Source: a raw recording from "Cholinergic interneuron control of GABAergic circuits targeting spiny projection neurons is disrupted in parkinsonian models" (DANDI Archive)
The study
The authors ask how striatal cholinergic interneurons, which release acetylcholine, act on GABAergic interneurons that regulate spiny projection neurons, comparing healthy mice with Parkinson's disease models.

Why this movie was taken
It is one of many repeated trials measuring electrically evoked acetylcholine release in control and model mice. This is a control male C57BL/6 mouse (mouse 1, slice 1, field 1, trial 3), in a 280 µm sagittal live brain slice. Two-photon imaging (920 nm) shows GRAB-ACh3.0, a membrane sensor that brightens on binding extracellular acetylcholine. Left: fluorescence, fixed contrast. Right: dF/F against the 3 s before the pulse, black -20%, white +150%. The field is a 50 µm disc; black corners and central dot are unscanned. Movie pixels are 0.13 µm (raw about 0.39 µm, enlarged 3x). The clip runs 0 to 10.38 s, 203 frames, about 51 ms apart. One electrical pulse is logged at 4.95 s, from a bipolar electrode outside the field. Smoothing in space and over 3 frames limits fine detail and exact timing; fine flicker is photon noise; motion and bleaching are uncorrected. No structures are labelled.

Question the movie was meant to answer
Does the sensor signal change around a single pulse, and if so when, where, how much and for how long?

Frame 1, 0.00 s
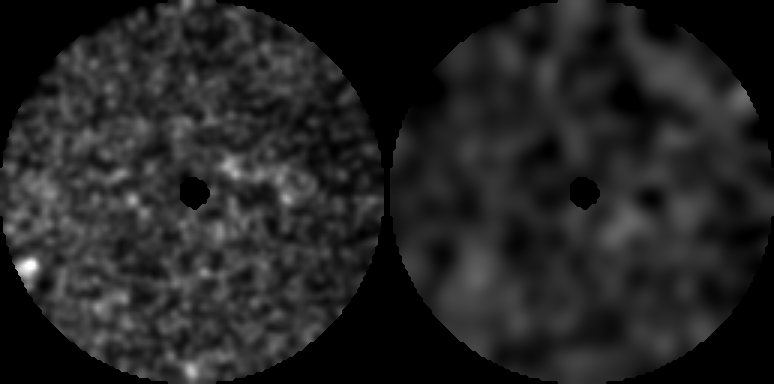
The striatal tissue in this 50 µm disc is at rest, with sensor-bearing membrane spread through a dense neuropil and no sign of coordinated acetylcholine release. Cholinergic interneurons make up only about 1-2% of striatal neurons, but from other work each is known to weave a huge, heavily branched axon through the tissue, and many fire spontaneously even in slices. Their acetylcholine acts on nicotinic receptors, including those on some GABAergic interneurons and dopamine axons, and on muscarinic receptors, including autoreceptors that restrain further release. Acetylcholinesterase then destroys it quickly. GRAB-ACh3.0, built on a muscarinic receptor scaffold, reports the transmitter reaching the membrane, not the firing of any one cell.

The single pulse at 4.95 s should excite local axons, probably both cholinergic fibres and others, and test how much acetylcholine they release and how long it lasts. For now, sensor fluorescence is dim and grainy across the neuropil, with a few brighter spots that could be denser sensor expression or autofluorescent material. The dF/F is low and patchy, and one frame cannot separate these patches from photon noise. Tonic acetylcholine may be present, but it would be hidden inside the baseline.

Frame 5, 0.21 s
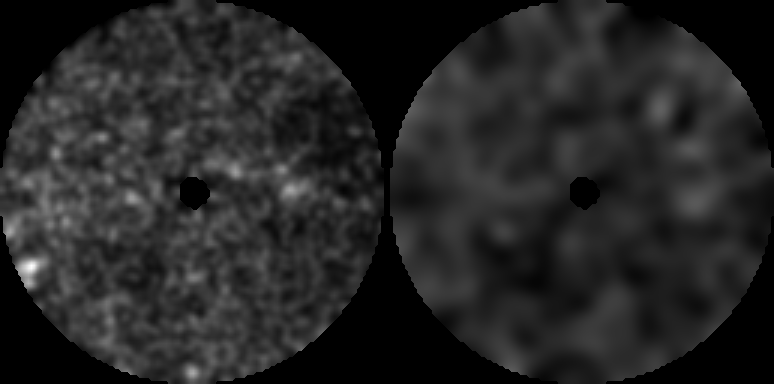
The striatal tissue stays at rest over these 0.2 s, with no acetylcholine release that rises above the noise. The faint dF/F patches rearrange from frame to frame rather than growing or spreading from a source, so most of the patchiness in the first note is best read as photon noise. Released acetylcholine would be expected to hold GRAB-ACh3.0 bright across several frames, because the sensor unbinds over hundreds of milliseconds or longer.

The few brighter spots, by contrast, keep their places in the neuropil, as does a dimmer area near one edge. They are therefore real features of the tissue: probably uneven sensor expression or autofluorescence for the spots, and perhaps a cell body or fibre bundle with little sensor membrane for the dim area. This quiet does not show that the cholinergic interneurons are silent, since steady tonic release would sit within the baseline and small local events could be lost in the noise.

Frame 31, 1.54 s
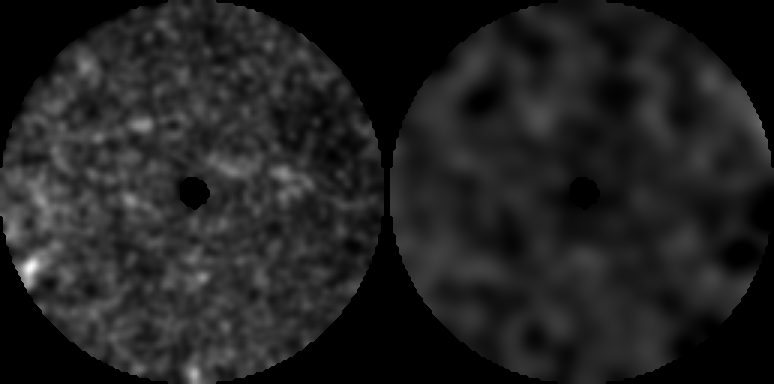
The striatal tissue remains at rest for another 1.3 s, with no acetylcholine release that GRAB-ACh3.0 can separate from noise. Patches of dF/F, including the stronger ones over the dim, sensor-poor side where photon counts are lowest, come and go without persisting or spreading.

In other slice recordings, cholinergic interneurons often fire at a few spikes per second, so some spontaneous release probably occurred in this interval. If so, it was probably too sparse and unsynchronised across their overlapping axons, and too quickly cleared by acetylcholinesterase, to lift the whole field. Silent local axons would look the same here.

The field average is not flat, however. It starts about 6-7% above the later reference level and slides to about 3% by 1.5 s. Other control slices begin with a similar decline, so bleaching or settling as scanning starts is likelier than ambient acetylcholine falling, although the sensor alone cannot tell them apart. The brighter spots and short streaks beside the dim area hold their places, so the tissue is not drifting noticeably.

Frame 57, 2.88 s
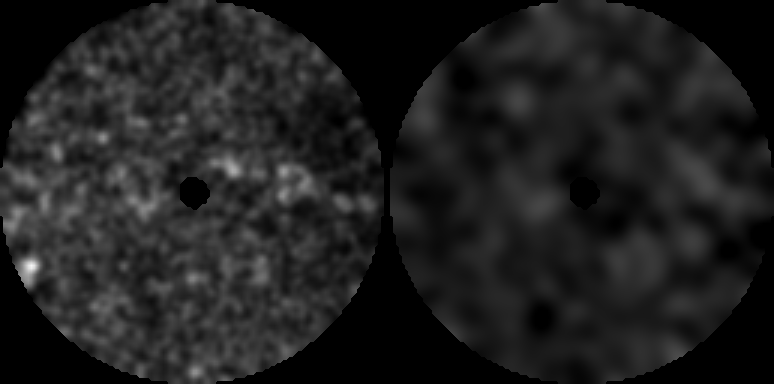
The striatal tissue stays at rest through 2.88 s, with no acetylcholine release that stands out from noise. The short streaks bordering the sensor-poor area look a little brighter in the latest frame, and a faint dF/F band lies near them. However, that band is no stronger than patches that came and went elsewhere in this interval, and it was absent about 0.2 s earlier, so it is not evidence of release from a local axon. A real local event would have to persist or recur at the same site.

From about 1.95 s the recording is inside the dF/F reference window, so an average near zero is now partly built in and says little about the level of ambient acetylcholine. What the quiet does show is that no large, synchronous release is under way before the pulse. The cholinergic axons' vesicle supply and autoreceptor tone remain unseen, though both would probably shape the evoked response.

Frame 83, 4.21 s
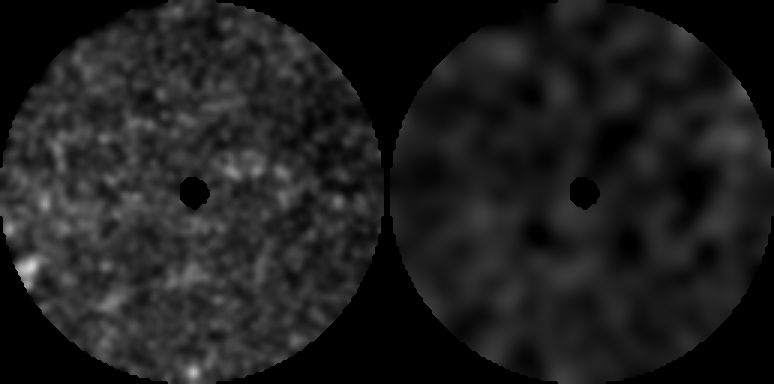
The striatal tissue is still at rest at 4.21 s, about 0.7 s before the pulse, with no acetylcholine release that stands out from noise. The faint dF/F band near the streaks bordering the sensor-poor area does not hold its shape or strengthen. The streaks themselves brighten and fade without a matching dF/F rise that lasts, which supports reading the band as noise rather than release from a local axon. The largest dF/F swings still fall over the sensor-poor side, where photon counts are lowest.

The cholinergic axons have therefore gone more than 4 s without a visible field-wide release. Acetylcholine from a large recent burst is unlikely to be activating their muscarinic autoreceptors as the pulse approaches, although tonic acetylcholine could still be doing so unseen. Any rapid, field-wide rise locked to the pulse should be easy to tell from this background, whereas a weak response confined to a few micrometres might not be.

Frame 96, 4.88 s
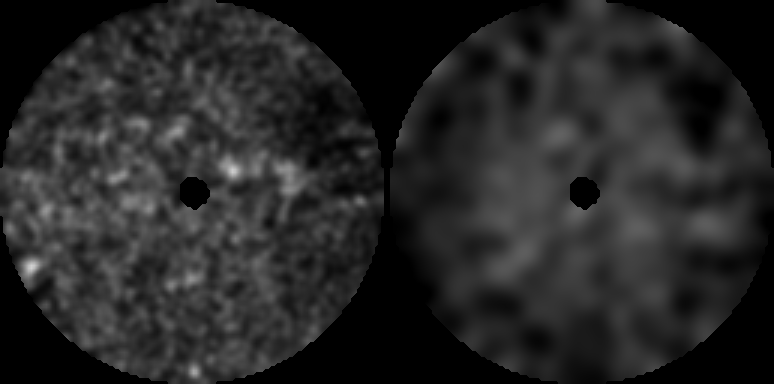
Acetylcholine release is probably just beginning to register. The neuropil has gone from its usual noise at 4.78 s to a broad GRAB-ACh3.0 rise at 4.88 s, roughly 20-25% dF/F over much of the central field. Earlier patches were small and scattered, whereas this one joins many micrometres of tissue at once, as expected if many overlapping cholinergic axon branches released together.

The frame is labelled about 0.07 s before the logged pulse, but smoothing over three frames can carry the first post-pulse signal backward. An evoked response is therefore more likely than release that anticipated the pulse, although a spontaneous synchronous event or a brief electrical artefact remains possible until the rise is seen to persist.

The rim and part of the sensor-poor area lag behind the centre. This need not mean that acetylcholine is spreading outward, since the disc is probably scanned in a spiral and parts of one frame are sampled at different times around the pulse.

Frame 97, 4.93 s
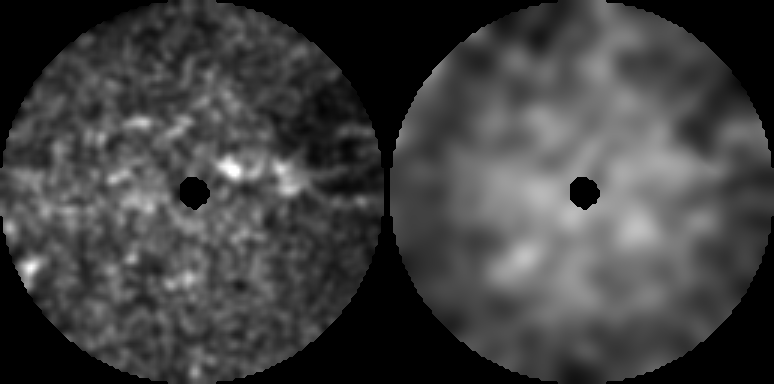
The striatal tissue is now in a steep, field-wide acetylcholine rise, as expected if the pulse fired many cholinergic axons almost together. GRAB-ACh3.0 climbs from about 20-25% to roughly 60-80% dF/F across the central neuropil within one 51 ms step, with small areas near 100%. This growth strengthens the evoked reading, though the three-frame smoothing means a brief electrical artefact is ruled out only if the signal holds in later frames.

Vesicle release probably took only milliseconds, so the climb would reflect sensor activation and smoothing more than ongoing release. The brightest patches, a few micrometres wide, grew where fainter ones already lay, perhaps near clustered release sites, but adjacent frames share data and noise. The streaks bordering the sensor-poor area also brighten, hinting that they carry working sensor and are not purely autofluorescent. The rim has now risen too, to about 30%; its lag may still be scan timing.

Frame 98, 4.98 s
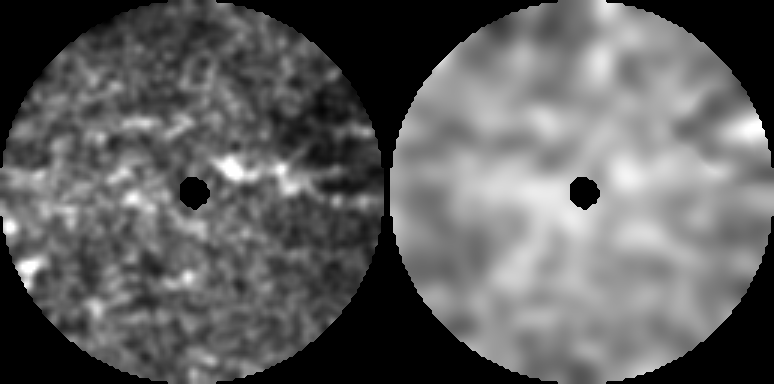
Evoked acetylcholine now activates GRAB-ACh3.0 across essentially the whole striatal field, with roughly 90-110% dF/F through much of the neuropil. The sensor is still climbing, but the centre gains less than in the previous step, probably because release was brief and binding is nearing its peak. A one-frame electrical artefact, even smeared by smoothing, should not keep growing like this, so synchronous release from many cholinergic axons is now the stronger reading.

The rim has jumped from about 30% to roughly 60-90% on all sides. That fits the scan-timing explanation for its lag better than acetylcholine diffusing from the centre, which acetylcholinesterase would be expected to limit.

The strongest patches have partly shifted, which weakens the earlier suggestion that they mark clustered release sites. A streak in the sensor-poor area reaches the top of the dF/F scale near the edge; it may carry responsive sensor membrane, but its dim surroundings make the ratio unreliable.

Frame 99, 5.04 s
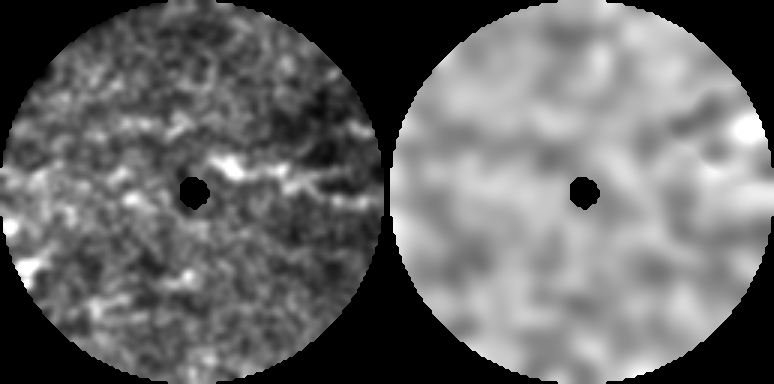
Acetylcholine's action on GRAB-ACh3.0 is now at its peak averaged over the whole striatal field, at about 93% dF/F. The innermost neuropil has already turned over, slipping from about 105% to 97%, tissue farther out is just levelling near 90%, and the rim catches up to about 94%. Sensor unbinding therefore now matches or slightly exceeds new binding. That does not require the axons to be releasing still: free acetylcholine may already be falling as acetylcholinesterase breaks it down, because the sensor lets go more slowly.

The near-even level fits many overlapping cholinergic axons supplying the whole disc. The centre-to-rim order again fits scan timing, and there is no sign of a local source.

The streaks in the sensor-poor area stand out more in fluorescence, and one site near the edge remains at or above the top of the dF/F scale, supporting responsive sensor membrane there. Gaps beside them stay near 50-60%, perhaps where a cell body or fibre bundle excludes sensor-bearing membrane, although photon counts are low and adjacent frames share data.

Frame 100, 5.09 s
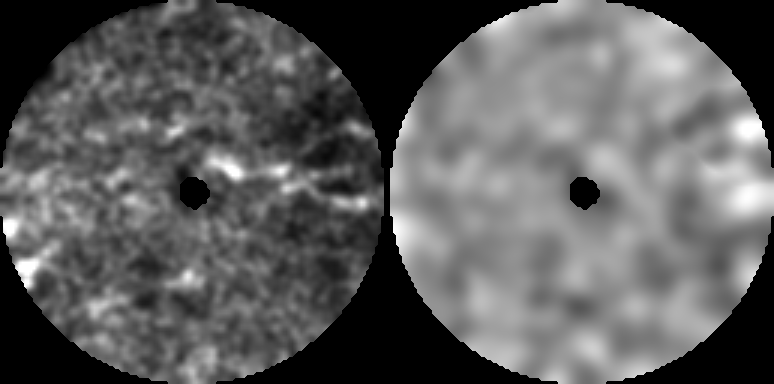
Acetylcholine's effect on the sensor has passed its peak across the striatal neuropil, with GRAB-ACh3.0 in the centre falling from about 95% to roughly 75-85% dF/F in one step. The loss is broad rather than a flicker of separate patches. Unbinding now clearly outpaces new binding, as expected if release was brief and acetylcholinesterase is clearing the transmitter. Autoreceptors are probably not needed to explain so early a fall, since a single pulse drives little further release to restrain. One step, smoothed over three frames, cannot give a reliable decay rate.

The rim has begun to fall too, from about 94% to 83%, so it now sits slightly above the centre. Since it also rose later, scan timing explains the lag more simply than slower clearance there.

In the sensor-poor area, two sites on the streaks now sit near the top of the scale. They may carry responsive membrane, but low photon counts prevent any claim of prolonged local release.

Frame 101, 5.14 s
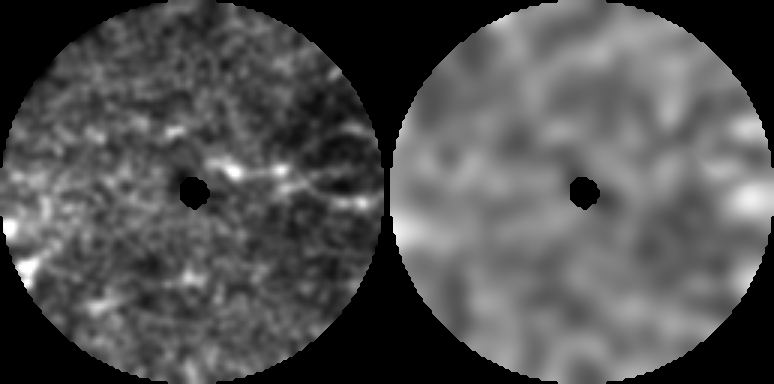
Acetylcholine is leaving the sensor across the whole striatal field. The central neuropil drops again, from about 75-85% to roughly 55-70% dF/F. This second broad step down makes a true decay much more likely than a noisy plateau, and fits brief release followed by rapid clearance, probably by acetylcholinesterase with some diffusion.

The signal cannot fade faster than GRAB-ACh3.0 lets go, so losing over a third of the peak in about 0.1 s suggests that unbinding here is at the fast end of the range I gave earlier, and that little free acetylcholine remains to rebind. Axonal release has therefore probably largely stopped, although weak continuing release could be hidden.

The rim falls at about the same pace, from about 83% to 67%, and stays a little above the centre, as scan timing predicts. In the sensor-poor area, one streak site dims clearly while the other stays near the top of the scale, but the low photon counts there do not support a claim of slower local clearance.

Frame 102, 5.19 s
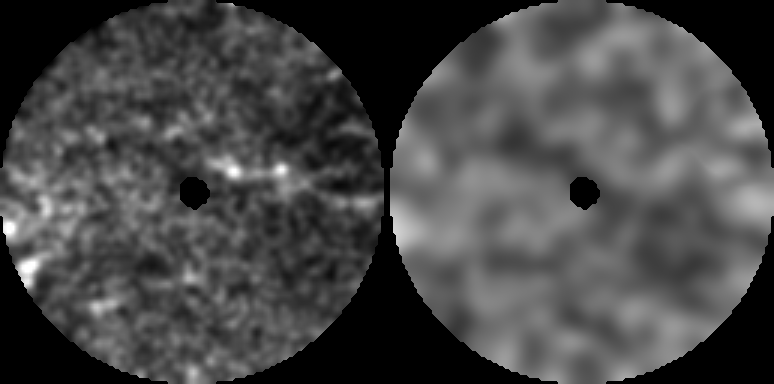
Acetylcholine continues to leave the sensor, but the fall looks smaller this time. GRAB-ACh3.0 in the central striatal neuropil slips from about 55-70% to roughly 40-60% dF/F, a smaller drop than either of the last two. A slowing decline is expected as fewer sensors remain bound, and residual acetylcholine rebinding could add to it. One smoothed step cannot separate these or show a second, slower phase.

The loss is uneven: a band beside the centre deepens to about 20%, where a low patch already lay, while tissue on its other side holds near 60%. Faster clearance by acetylcholinesterase there is possible, but patches this size also arose from noise before the pulse.

In the sensor-poor area, the streak site that had stayed near the top of the scale now dims to about 100%, which weakens any case for prolonged local release. A bright spot at the opposite edge stays high in dF/F, so it probably carries responsive sensor rather than autofluorescence alone.

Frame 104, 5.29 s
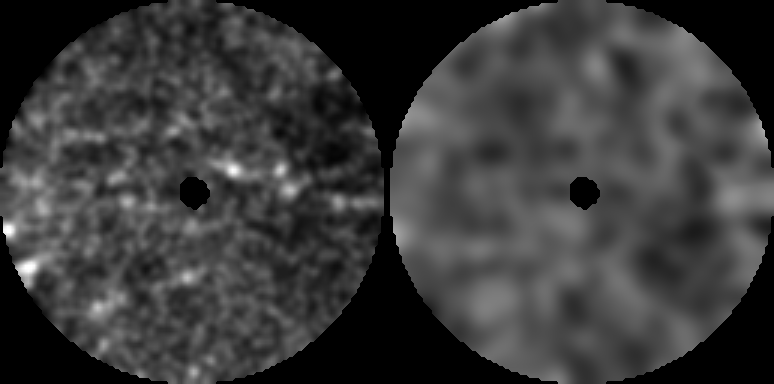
The evoked acetylcholine signal keeps fading across the striatal field, with GRAB-ACh3.0 in the central neuropil dropping from about 40-60% to roughly 25-45% dF/F over 0.1 s. It has lost more than half its peak in about 0.25 s, yet most tissue is still above baseline. That fits one brief release followed by clearance and unbinding, with no second rise to suggest a further volley from the cholinergic axons. Free acetylcholine has probably fallen further than the sensor shows, so nicotinic receptors on GABAergic interneurons may have seen a shorter pulse than this tail.

The low band beside the centre breaks into shifting patches, while its once brighter neighbour falls to a similar level, weakening the idea of faster local clearance there. Another low area, bordering the sensor-poor side, persists near 10%, but smoothing and low photon counts could explain it. The streak site near the edge eases to about 75%, and the opposite bright spot also dims, so both follow the general decay.

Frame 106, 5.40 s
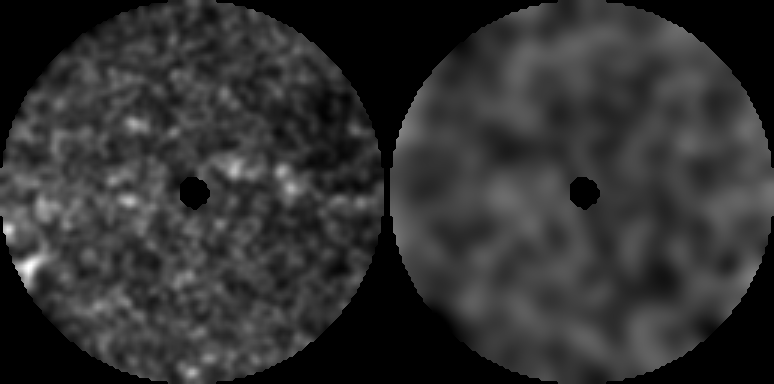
Acetylcholine's imprint on the striatal field is now mostly gone. GRAB-ACh3.0 in the central neuropil eases from about 25-45% to roughly 15-35% dF/F over 0.1 s. About three-quarters of the peak has therefore been lost within some 0.4 s, and the decline is gentler than just after the peak, as expected when fewer sensors remain bound. Nothing re-brightens as a whole, so the cholinergic axons show no sign of a second synchronous volley. Muscarinic signalling, including through autoreceptors on those axons, probably outlasts this tail because it runs through G proteins, but the sensor cannot report that.

The low area bordering the sensor-poor side shrinks and breaks up as its surroundings fall toward it, weakening any case for a site of unusual clearance. The streak site near the edge drops to about 40%, still following the general decay. A small rim area dips below baseline; noise or slight movement there is likelier than acetylcholine falling below its resting level.

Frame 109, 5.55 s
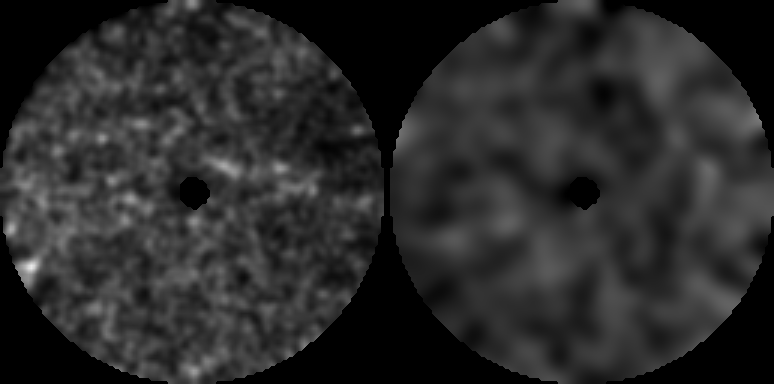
Acetylcholine's effect on the sensor is fading into a shallow tail. Over 0.15 s, GRAB-ACh3.0 in the central striatal neuropil slips only from about 15-35% to roughly 5-25% dF/F, far less per frame than just after the peak. Most tissue still sits slightly above baseline 0.6 s after the pulse. The last bound sensors letting go could explain this tail, as could a little residual acetylcholine or weak, unsynchronised release from cholinergic axons that resume firing. The sensor cannot separate these, and no renewed field-wide rise points to another synchronous volley.

The small rim area that had dipped below baseline recovers within one frame, supporting noise or movement there. The low patch toward the sensor-poor side also fills in and others appear elsewhere, so it gives no evidence of a fixed site of faster clearance. The streaks remain visible in fluorescence while their dF/F is now modest, so their resting brightness comes from sensor density or autofluorescence rather than lingering acetylcholine.

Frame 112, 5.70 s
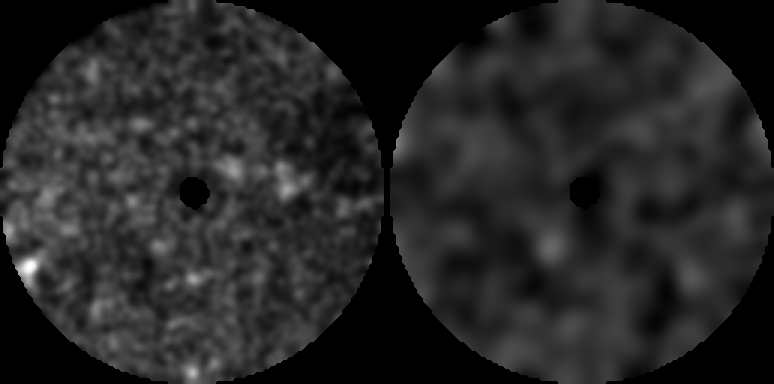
The acetylcholine sensor has nearly returned to rest, with GRAB-ACh3.0 in the central striatal neuropil easing from about 5-25% to roughly 0-20% dF/F over 0.15 s. The tissue is now hard to tell from its pre-pulse state by eye, about 0.75 s after the pulse, but the field average is still about 8% above baseline, well outside its pre-pulse frame-to-frame scatter of about 1%. Most of the evoked acetylcholine has probably been cleared, while some extra sensors remain bound or a little transmitter lingers. Bleaching would lower the signal, so it cannot account for this residue.

A small patch near the centre reaches about 35% in the last two frames, but smoothing makes those frames share data and similar patches arose before the pulse, so it does not show local release. The higher patches over the sensor-poor side also fade or rearrange, leaving no sign of a lasting source there.

No rebound or second field-wide rise appears, although sparse spontaneous firing of cholinergic interneurons could already have resumed unseen.

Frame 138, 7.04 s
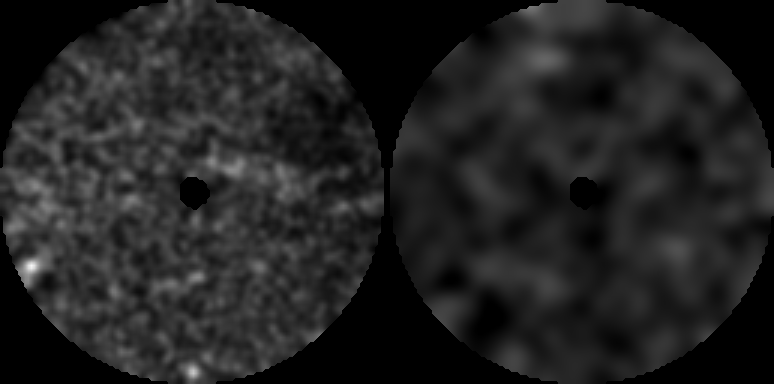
The striatal tissue settles back to rest over these 1.3 s. Averaged over the field, GRAB-ACh3.0 eases from about 8% dF/F to roughly 5% near 5.9-6.1 s and to within about 2% of baseline by 6.3-7.0 s, with no second field-wide rise. The cholinergic axons therefore show one synchronous release, with no sign of a later volley, and a thin tail of the response outlasts the first second after the pulse, longer than single patches suggest by eye. The patch near the centre seen at 5.70 s is gone by 5.91 s, and later patches move about without persisting, so none marks a local source.

In other work, cholinergic interneurons often pause after activation, including in slices after thalamic input [PMC12187130], which could lower tonic acetylcholine. The field shows no sustained dip below baseline here. Pauses may last only around 200 ms [PMC8878708], so one could have ended while the sensor's tail still covered it. Alternatively, no pause occurred, or resting acetylcholine was too low for its loss to register; a dip of a few percent would also be missed.

The streaks and bright spots keep their places, so tissue movement probably contributes little to the return.

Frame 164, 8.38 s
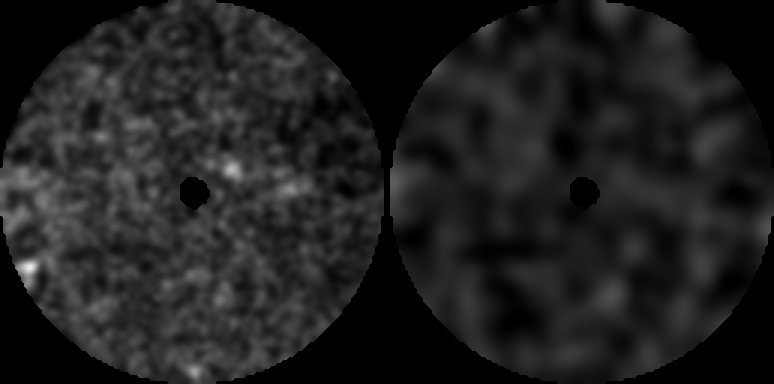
The striatal tissue stays at rest through 8.38 s, about 3.4 s after the pulse, with no second acetylcholine release that stands out from noise. GRAB-ACh3.0 in the neuropil hovers near zero dF/F, averaging about 1%. A brighter patch at 7.50 s, toward the sensor-poor side, is largely gone by 7.71 s, so it gives no evidence of release from a local axon.

In other work, the pause in cholinergic interneuron firing can be followed by rebound spiking. No field-wide rebound appears here, though scattered, unsynchronised spikes would be missed, as they would have been before the pulse.

The steady return to the reference level suggests that the single pulse left no large, lasting change in ambient acetylcholine. A change of a few percent could not be told from slow drift, since the sensor signal also slid by several percent before the pulse. Nor does the quiet show that the axons have recovered their full capacity to release: vesicle refilling and any lingering autoreceptor inhibition would be tested only by another pulse.

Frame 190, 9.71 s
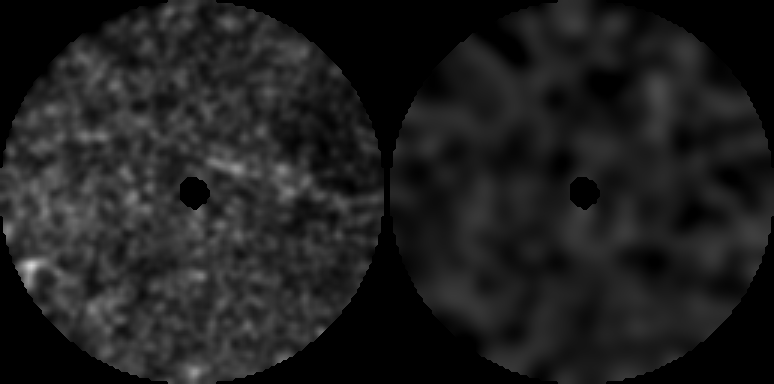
The striatal tissue is quiet for most of the interval through 9.71 s, but the sensor shows one weak, broad rise. Averaged over the field, GRAB-ACh3.0 climbs from about -1% dF/F near 8.6 s to about 5% at 8.94 s and falls back toward zero by about 9.5 s. The gain is uneven, roughly 8-12% toward the sensor-poor side and near zero in the opposite lower part of the disc. Swings this large and broad did not occur during the quiet before the pulse, so it could be sparse spontaneous release, perhaps from one or a few cholinergic axons. It is only about a twentieth of the evoked peak and happened once, so a fluctuation in illumination or a slight focus shift cannot be excluded. It is not a second field-wide volley.

Within it, small bright patches bordering the sensor-poor area shift from place to place, so none marks a repeatedly active release site.

The streaks beside the sensor-poor area now line up as a thin, nearly continuous line, while dF/F along them stays low. They probably belong to one sensor-bearing process or a membrane border, seen more clearly by chance or after a slight focus shift, rather than acetylcholine released along a fibre. The bright spot at the opposite rim also looks dimmer and more curved, which noise or slight movement could explain.

